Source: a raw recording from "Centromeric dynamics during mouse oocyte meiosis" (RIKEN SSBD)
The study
Confocal time-lapses of mouse oocytes in meiosis, concerned with SUMO, PIAS ligases, Sgo2 and PP2A at centromeres, and with centromeric cohesion. In this set, dominant-negative PIAS is tethered to kinetochores through a Rec8 fragment fused to CENP-C. Judging by the names, the fragment is cleavable in some oocytes (Rec8f) and non-cleavable in others (Rec8f(nc)).

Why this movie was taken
It is one of several recordings of the cleavable version, collected alongside the non-cleavable one for comparison. Left panel: fluorescence, green is mNeonGreen on the PIAS(dn)-Rec8f-CENP-C fusion, magenta is H2B-mCherry (chromosomes); maximum projection of 10 planes 2.6 µm apart, so depth is lost. Right panel: transmitted light, middle plane only. Field 30 µm, 0.119 µm per pixel. 161 frames, about 5.86 min apart, 0 to 937.1 min; the stage at the first frame is not recorded. Whole-field jumps are probably the microscope re-centring. Images are smoothed, gamma 0.8, with one fixed contrast per channel, so a weak channel can show mostly background. Bleaching is uncorrected; one frame is missing and black.

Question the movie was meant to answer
Where and when is the tethered fusion detectable during meiosis, and how do the chromosomes behave in an oocyte expressing it?

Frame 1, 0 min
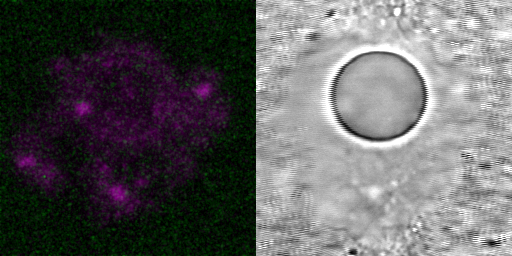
This mouse oocyte is still in prophase I arrest, with its germinal vesicle intact. The transmitted-light plane shows a large, smooth nucleolus about 11 µm across inside a granule-poor nucleus. H2B-mCherry marks decondensed chromatin spread through the nucleus and over the nucleolus, with a few denser clumps, one beside the nucleolus. These are probably chromocentres, where pericentromeric heterochromatin from several chromosomes clusters.

When an oocyte resumes meiosis, Cdk1 activity rises, the nuclear envelope breaks down, and the bivalents condense and align on a spindle. Rec8 cohesin holds each bivalent together. At anaphase I, separase cleaves Rec8 on the arms, while Sgo2-PP2A keeps centromeric Rec8 dephosphorylated and therefore protected, so sister chromatids stay paired until meiosis II.

The fusion uses CENP-C to bring dominant-negative PIAS to kinetochores, presumably to impair local SUMOylation. Its Rec8 linker should let separase cut PIAS and its mNeonGreen tag away from CENP-C, although where the tag sits relative to the cut site is not given.

No mNeonGreen foci stand out from the background, even at the chromatin clumps. The fusion may not yet have accumulated, or may be too dilute to detect; this frame cannot distinguish these.

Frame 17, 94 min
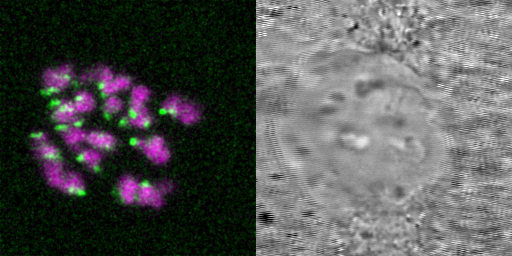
The oocyte has resumed meiosis, and by 94 min its chromatin has resolved into compact, separate bodies, probably bivalents, not yet aligned on a plate. Between 47 and 59 min the large nucleolus shrank and disassembled, while H2B-marked chromatin went from diffuse to condensed by 64. Both fit rising Cdk1 activity and germinal vesicle breakdown. The nucleus, about 26 µm across at 47 min, is only about 20-22 µm across at 94, in the plane seen. It still has a thin, sharp outline, so the envelope has probably become leaky while a remnant of membrane or lamina persists. The oocyte is therefore just entering prometaphase I.

The fusion becomes detectable at this same step: no mNeonGreen foci stand out at 59 min, then they are faint at 64, clear at 70-76 and brighter at 94. They lie largely at chromosome ends, as expected for kinetochores on mouse telocentric chromosomes. An onset so soon after nucleolar loss suggests better access to kinetochores through a leaky envelope, or centromere compaction, more than steady translation alone, but the movie does not separate these.

Some foci project beyond the chromatin bulk. Microtubule pull could do this, though end-placed kinetochores would also look this way, and the spindle is unlabelled. Tag retention is expected now, since separase normally stays inhibited until anaphase.

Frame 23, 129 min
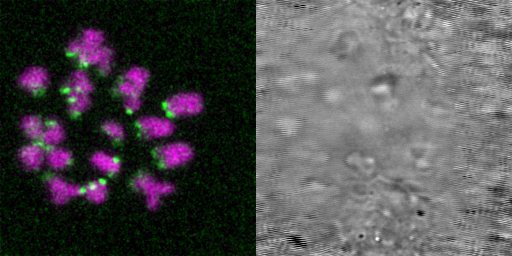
The bivalents are rearranging in early prometaphase, opening out into a ring-like array with their kinetochores mostly facing its centre. At 94 min several foci lay on the outer edge of a crowded, lopsided cluster; by 129 min the bodies are compact, better separated and around a sparse centre, where one small body remains. Known work in mouse oocytes describes such a belt around a ball of microtubules from many organising centres. That is probably happening here, with inward pull on kinetochores and outward push on arms. Many bivalents carry foci only at their inner end, so there is no sign yet of stretching toward opposite poles.

The nuclear region's sharp outline persists to about 111 min, fades at 117-123 and is gone by 129, as nucleoplasm and cytoplasm mix. The last envelope remnant is therefore lost roughly an hour after the nucleolus.

The fusion stays at kinetochores, without a clear further rise.

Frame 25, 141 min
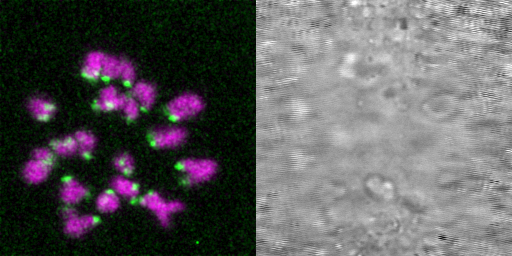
The oocyte is still in early prometaphase I. Its bivalents are shuffling individually within the belt, which has neither collapsed into a plate nor elongated. Most kinetochores still face inward, most clearly on the bivalents along one flank. Part of the displacement is shared by the whole set and may be cell or stage drift, but neighbours also change relative positions. A square group of four bodies loosens into a short chain by 135 min, and one bivalent next to it becomes separate. Such uneven movement over 6 to 12 min fits transient, unbalanced microtubule contacts, although microtubules are not visible.

A few bivalents carry mNeonGreen at two well-separated corners, probably homologous kinetochores held at different angles. This was already visible on one at 129 min, and could be a step towards biorientation. However, no bivalent is clearly stretched between opposing kinetochores.

The fusion remains at kinetochores, with no sign of release. Unequal brightness within pairs may reflect depth and the coarse plane spacing as much as unequal loading.

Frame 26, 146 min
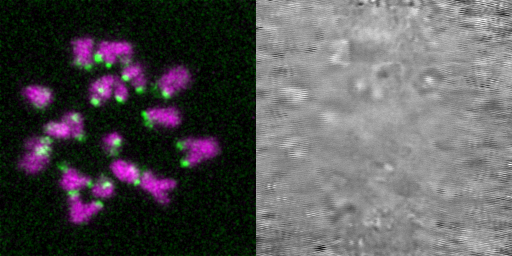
The oocyte remains in early prometaphase I, with its bivalents still jostling in an open belt around the sparse centre. The whole set shifts by roughly 2 µm, which may be cell or stage drift. Beyond that, single bivalents differ from the shared movement by up to about 1 µm, and two neighbours in the crowded outer group now show a gap. Unbalanced, short-lived microtubule contacts remain the likely cause.

Bivalents are also turning. On one flank, a bivalent now shows two clear foci at the tips of a notch. The second was faint at 141 min, but their spacing is almost unchanged, near 2 µm, so this looks more like rotation or a depth change than stretching. A bivalent on the opposite side has similarly taken on a V shape with mNeonGreen at both tips. Because the flank pair still faces inward together, separated foci alone are weak evidence for biorientation.

The fusion persists at kinetochores, giving no sign of separase cleavage.

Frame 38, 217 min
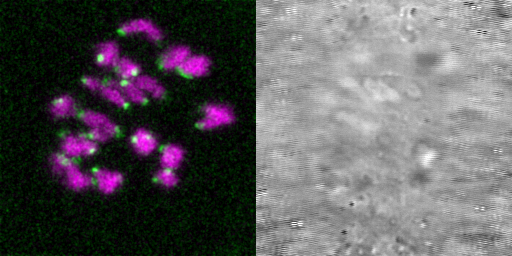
The oocyte is progressing through prometaphase I, and some bivalents now appear to be biorienting. On one flank of the belt, a bivalent draws out by about 170 min, with mNeonGreen at both ends. By 193-205 min, a second slender one lies nearby, its end foci about 5-6 µm apart, against near 2 µm for the earlier inward-facing pairs. At 217 min, several elongated bodies on this side share roughly one diagonal axis. This suggests that homologous kinetochores are pulled toward opposite poles of an emerging bipolar spindle, with arm cohesion resisting, although overlap in the projection could exaggerate some lengths.

The transition is uneven: the isolated bivalent on the opposite flank stays compact, its kinetochores still facing inward, and the uppermost one is bent. The sparse centre has partly filled, but there is no metaphase plate.

Kinetochore foci persist at essentially undiminished brightness, so there is no sign of separase release.

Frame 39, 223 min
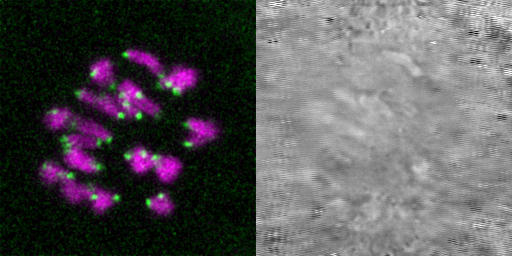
Prometaphase I continues, with biorientation probably spreading to another bivalent. The uppermost one, bent at 217 min, has straightened into a slender rod roughly parallel to its stretched neighbours, with mNeonGreen at one tip and a weaker focus near the other, about 5 µm away. It also appears as a rod in the transmitted-light plane, so it lies fairly flat. Beyond a shared shift of about 2 µm, it has moved roughly 1 µm inward. Opposing kinetochore pulls on still-joined homologues would explain this, although the faint focus might belong to the adjacent bivalent.

Others lag. The isolated bivalent also moves inward, but both its foci, now distinct and about 2.4 µm apart, still face the centre in a V. Two touching bivalents on the lower flank have separated, each with inward-facing foci. No plate has formed.

The fusion remains at kinetochores, as bright as before, giving no sign of release.

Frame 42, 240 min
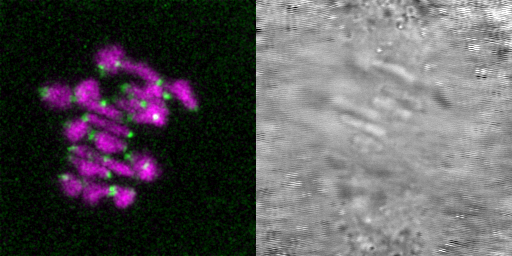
The bivalents are now congressing, turning the open belt into a crude stack as prometaphase I advances. Outliers on one flank move inward, mostly after 228 min. The isolated bivalent travels with its kinetochores facing the centre, then joins the upper cluster, and the lowest one closes up with its neighbours. Both gain roughly 3-4 µm on the rest of the set. The sparse centre has largely gone.

Many bivalents lie side by side, stretched roughly across the stack, one with end foci about 5.6 µm apart. A plate forming perpendicular to the pull is what a bipolar spindle would produce. Another, an arch at 228 min, opens into a rod by 240, probably biorienting. The uppermost rod appears bent or overlapped at 228 min, so its straightening may not have been stable.

Alignment remains incomplete: one bivalent juts out sideways, and several are still round. Fusion foci persist, and no homologues visibly separate, so there is no sign of separase activity.

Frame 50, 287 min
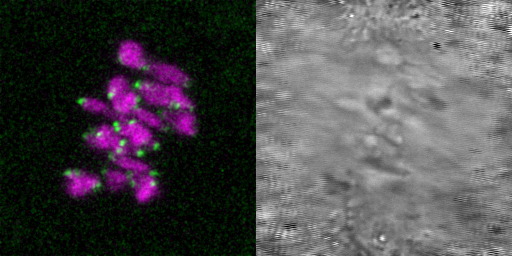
The oocyte has carried biorientation further in prometaphase I, but has not assembled a metaphase plate. By 264-269 min, several bivalents lie parallel as rods with mNeonGreen at both ends, including two neighbours on one flank. Their shared axis strengthens the case for a bipolar spindle pulling homologous kinetochores apart while arm cohesion resists, although microtubules remain unseen.

Congression is uneven. Around 246 min, one bivalent stands clear of the stack on the poleward side, and bodies there rejoin it by about 269-281 min. On the opposite side, a compact bivalent lags from 258 to 269 min, then draws closer by 281. These excursions suggest unbalanced attachments being corrected, though I cannot follow every bivalent through the overlaps.

At 287 min the stack is still ragged: the uppermost bivalent remains round with its clearest focus toward its stretched neighbour, and another juts out near the bottom. Kinetochore foci persist and no homologues have separated, so neither fusion cleavage nor anaphase is evident.

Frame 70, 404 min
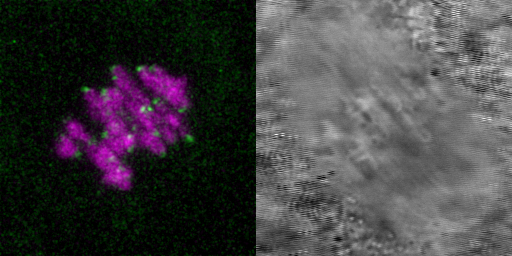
The oocyte has advanced through prometaphase I into a tighter, near-metaphase alignment, with a spindle that is probably bipolar but not settled. From 305 to 346 min, most bivalents become parallel rods, one with mNeonGreen at both ends about 5.5 µm apart, so homologues are probably under opposing tension while arm cohesion holds.

After 363 min the bivalents' shared axis turns by roughly 20-25°. The granule-poor zone turns the same way, as expected if the whole spindle rotates, since spindles exclude organelles. The gaps between rods then narrow and the stack shortens.

Stragglers persist. One compact body on the lower flank rejoins by 387 min, while two small neighbours stand apart at 387 and are closer by 404. Whether these are separate bivalents or loosely joined homologues is unclear.

Kinetochore foci remain but dim gradually, losing roughly 30% of their contrast since 287 min while H2B loses under 10%. Bleaching of mNeonGreen or slow loss of the fusion could do this. No homologues separate collectively, so separase release is an unlikely cause.

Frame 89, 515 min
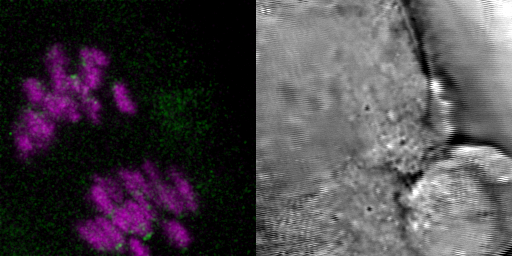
The oocyte has entered anaphase I, about 7.5 h after its nucleolus disassembled. At 504 min the bivalents are still one stack; at 510 they have begun to part, and by 515 two chromosome sets lie about 16 µm apart. These are probably homologues moving to opposite poles after separase cut arm Rec8. One chromosome stands off to the side of the upper set and may be lagging.

The oocyte divided without a tidy metaphase plate. The spindle kept turning, and from 422 to 480 min compact bivalents lay outside the stack, several with foci facing it, probably because of poorly balanced attachments. The stack tightened by 492-504 min, with a few bodies still at its edge.

The fusion is not abruptly lost when homologues part. Kinetochore foci, which had continued to dim slowly, mark both separating sets at 510 min about as brightly as before. At 515 a similar number remain, but fainter. Separase cleavage of the linker could contribute, yet H2B dims as well, so depth or rapid movement may explain part of it.

A notch in the cell border near the lower set may be the cytokinetic furrow, but completed polar body extrusion is not shown.

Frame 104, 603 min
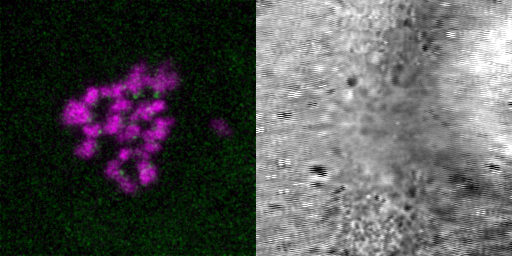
The oocyte has completed chromosome separation in anaphase I, and one daughter set has passed through a compact, interkinesis-like stage and is probably entering prometaphase II. At 521 min a dark cleft runs between the two sets, as expected of a cytokinetic furrow, although final polar body closure is not seen. The upper set leaves the field by 527-533. The followed set gathers into a compact cluster about 10-11 µm across by 562-574 min, then opens from 586 min into a loose array 14-16 µm long by 603 min. In other mouse oocytes, about 40 min from anaphase to interkinesis and a further 40 min of interkinesis precede individualisation in prometaphase II (PMC6680117), which matches this timing. A new spindle pushing and pulling on dyads would explain the opening, although tilt could contribute, and I cannot tell dyads from single chromatids.

Many discrete mNeonGreen foci are clear again at 556-586 min, approaching their brightness just before the split, and they fade by 603. H2B also dimmed and brightened over 515-574, so much of the anaphase dip was probably depth, tilt or compaction rather than complete tag release. Newly made fusion loading after separase activity fell is another possibility.

A dim, separate H2B body appears only at 603 min; a stray chromosome or polar-body chromatin is possible.

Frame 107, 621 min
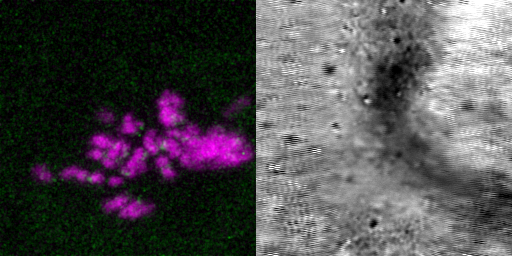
The oocyte's followed chromosome set is dispersing in prometaphase II, and has formed no metaphase II plate yet, while a second, larger chromatin mass comes up against it. By 609 min a small group has separated from the lower side of the set, and it stays apart. By 621 min small H2B bodies trail in a chain on the side away from the mass. Unbalanced microtubule pulls on newly forming attachments would do this, and wide dispersal need not be a defect: in normal mouse oocytes chromosomes reach up to about 15 µm from the centre in prometaphase II (PMC6680117). The small bodies might be single chromatids, implying weakened centromeric cohesion, but dyads seen end-on would look alike.

The dense mass appears at 615 min and lies against the array by 621, at least in projection. It is probably the other anaphase I set, within a polar body or returning after failed cytokinesis. The dim body I noted at 603 min, larger at 609, was probably its first glimpse rather than a stray chromosome.

Faint mNeonGreen foci persist among the loose chromosomes, so some fusion remains or has reloaded. The mass shows few, though overlap and depth may hide others.

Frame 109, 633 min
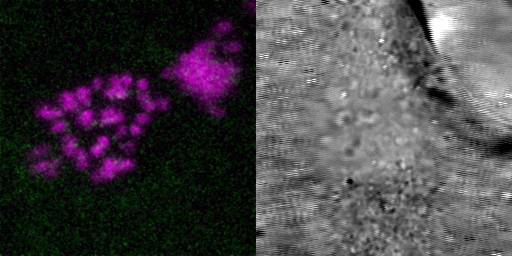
The oocyte's followed chromosome set is pulling back together into an open prometaphase II array. The trailing chain has closed up by 627 min, and the gap to the small group below narrows by 633. The chromosomes are now mostly separate, spread around and within a field about 16 µm long. This fits a young spindle redistributing them, and a granule-poor zone surrounds most of the set, but there is no plate. I still cannot tell dyads from single chromatids.

The larger chromatin mass separates from the array by 627 min and lies along the cell border at 633, which favours a polar body set over returned chromatin, although the projection leaves its compartment uncertain. It looks broader, with small lobes at its edge, perhaps loosening or simply rotating.

Faint fusion foci mark a few chromosome ends at 627 min and are weaker at 633, probably within the fluctuation already seen.

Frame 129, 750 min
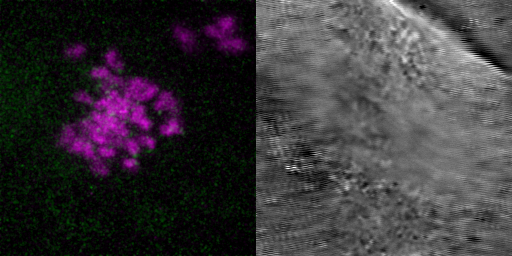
The oocyte has assembled what is probably a bipolar meiosis II spindle, but its chromosomes are not held in a stable metaphase II plate. At 650 min the followed set is still an open array. By 674 min it is congressing, and by 691 min it forms a rough stack of parallel, elongated chromosomes. Smooth, granule-poor zones flank the stack along the same diagonal, as expected of two half-spindles excluding organelles.

Alignment is repeatedly incomplete: bodies lie on both sides of the stack at 709 min, many rods line up again at 732, and by 750 the set is rounder and looser. Faulty attachments or weakened sister cohesion could explain this, although tilt may contribute; dyads and single chromatids remain indistinguishable. No collective split suggests anaphase II, consistent with the usual metaphase II arrest.

A few faint fusion foci persist, some at chromosome ends facing a pole. The larger mass leaves view; bodies near the cell border at 732-750 may be its dispersed chromatin or strays.

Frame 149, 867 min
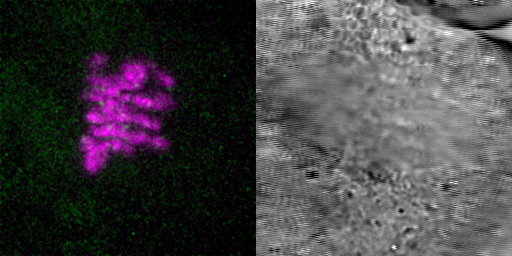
The oocyte has brought its wandering chromosomes back into a meiosis II stack, probably by microtubule-driven congression, although the alignment is wider and rougher than a normal metaphase II plate. At 767-791 min several bodies lie well outside the set, including a group of three about 9 µm away. Most outliers have joined by 826 min, but a poleward straggler, its long axis at first matching the neighbouring rods, is still clear of the stack at 861 and no longer stands apart at 867.

The rods' shared diagonal axis turns by roughly 20-30° between 826 and 867 min, mostly after 855, and the granule-poor zones turn with it, so the whole spindle is probably rotating. At 867 parallel rods still span about 10 µm along this axis, consistent with staggered attachments or weakened sister cohesion; dyads and chromatids remain indistinguishable. No collective separation suggests anaphase II.

The larger chromatin mass at 808-826 min overlies a compartment beyond the oocyte's border, which strengthens its identification as polar body chromatin. Only sparse, faint fusion foci persist.

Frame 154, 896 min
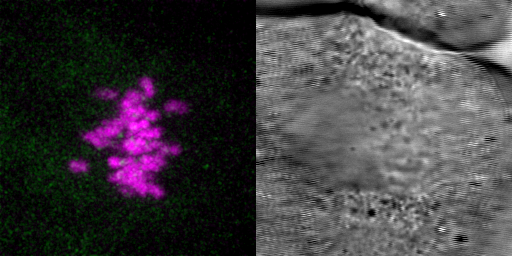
The meiosis II spindle is gathering most chromosomes into a narrower plate while still failing to hold a few, so the return described at 867 min was only temporary. The main stack reaches about 14 µm long, and its central column is about 6 µm wide, against some 10 µm along the spindle axis before. Attachments with more balanced pull could do this, though a changed viewing tilt would look similar.

Two rods slip out on one side by 873 min. One remains conspicuous, nearly rejoins at 890, then stands clear again at 896. On the opposite flank, a wedge of chromosomes points poleward, and a small body appears about 2-3 µm clear of the stack only at 896, within the granule-poor half-spindle. Single chromatids freed by weakened cohesion could wander like this, but so could dyads with faulty attachments.

Only these few leave, so there is no anaphase II. Sparse fusion foci flicker near the noise level, showing no clear loss or gain.

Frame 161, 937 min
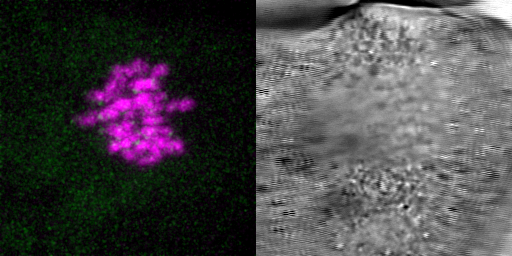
The oocyte ends the recording still in meiosis II, with a spindle that recaptures stray chromosomes but lets others slip poleward. The small body that stood clear at 896 min closes on the stack by 908, as do the two outliers near one end, so these chromosomes are probably still being moved by microtubules. By 925 min a long rod and a small body project from one flank; the body has rejoined by 937, while the rod touches the stack and still points poleward. On the opposite flank a chromosome juts out from 902 min onward. The rods' shared axis also turns by about 25° after 902 min, probably as the spindle rotates again.

Continual exchange fits chromatids that cannot biorient because cohesion is weakened, or dyads correcting faulty attachments; the movie cannot separate these. The stack is still about 13 µm long and ragged, between granule-poor half-spindles, with no anaphase II split.

About a dozen faint fusion foci remain among the chromosomes, at roughly a quarter of their prometaphase I contrast. More than half of that fall had accrued before anaphase I, so bleaching or slow turnover must be considered alongside separase cleavage, which remains unproven. The persistent foci show that not all of the tag has left.

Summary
The oocyte moved from prophase I arrest into meiosis II. Decondensed chromatin filled the germinal vesicle at 0 min. Chromatin condensed and the nucleolus disassembled by 47-64 min; the nuclear outline stayed sharp to about 111 min and was gone by 129. Bivalents formed an open belt with mostly inward-facing kinetochores (129-146 min). From about 170 min, some stretched along a shared axis, as expected when opposite poles pull on homologues still joined by arm cohesion. They congressed into a stack that repeatedly lost and regained members (240-504 min).

Chromosomes began to part between 504 and 510 min and were about 16 µm apart by 515, probably homologues separating after separase cut arm Rec8. A cleft lay between the sets at 521 min. The followed set compacted (562-586), dispersed and regathered (603-650), and formed a meiosis II stack from about 691 min, between granule-poor zones that are probably half-spindles. Individual chromosomes kept leaving and rejoining, without an anaphase II split by 937 min. The other set probably became polar body chromatin. Microtubules and cohesion were never labelled, so these mechanisms are inferred.

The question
The movie answers this partly. The fusion is undetectable to 59 min, appears at 64 as the nucleus breaks down, is clear from 70-76, and marks chromosome ends consistent with kinetochores throughout meiosis I. Foci are steady to about 250 min, then dim gradually to about half their early contrast before anaphase. They still mark both sets at 510 min, fade at 515-539, return clearly at 556-586, then persist faintly at about a quarter of early contrast (633-937). Separase cleavage at anaphase I may contribute, but there is no clean, lasting loss at the split. Two non-cleavable oocytes recorded the same day dimmed to similar fractions before and after anaphase, and one other cleavable oocyte regained foci in meiosis II. Focus brightness in these projections therefore does not demonstrate cleavage.

Chromosomes biorient and divide in meiosis I despite incomplete alignment, then align unstably in meiosis II. Stray meiosis II chromosomes also occur in the non-cleavable recordings, so this instability cannot be assigned to cleavage. No fusion-free control was available, and dyads cannot be distinguished from single chromatids.

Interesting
1. Anaphase I followed prolonged misalignment, with bodies outside the stack at 422-480 min and a few still at its edge at 504. Mouse oocytes are known to divide despite rare misaligned bivalents, probably because several tensionless kinetochores are needed for a strong checkpoint signal (PMC3898714). I am confident of the misalignment, not the cause. Imaging Mad2 and cold-stable microtubules, with fusion-free controls, would test it.

2. Meiosis II chromosomes keep slipping poleward (709-937 min), whereas normal mouse oocytes are reported to hold stable attachments from the end of prometaphase II (PMC6680117). At 633 min roughly two dozen bodies can be distinguished, against 20 dyads expected. Some sisters may have separated early. My confidence is low, because dyad lobes and overlap confuse counting. Chromosome spreads with kinetochore staining, plus Sgo2 and Rec8 staining, would decide.

3. Diffuse mNeonGreen-channel signal is stronger inside the cell than outside at 937 min, but a similar patchy signal was already present in the granular cytoplasm before anaphase I (480-504 min). It is therefore not specific evidence of released tag; unbound fusion or autofluorescence could explain it. Uninjected oocytes, separase inhibition, blots for cleaved product and cycloheximide would separate these, and would also test whether the 556-586 min foci are reloading.

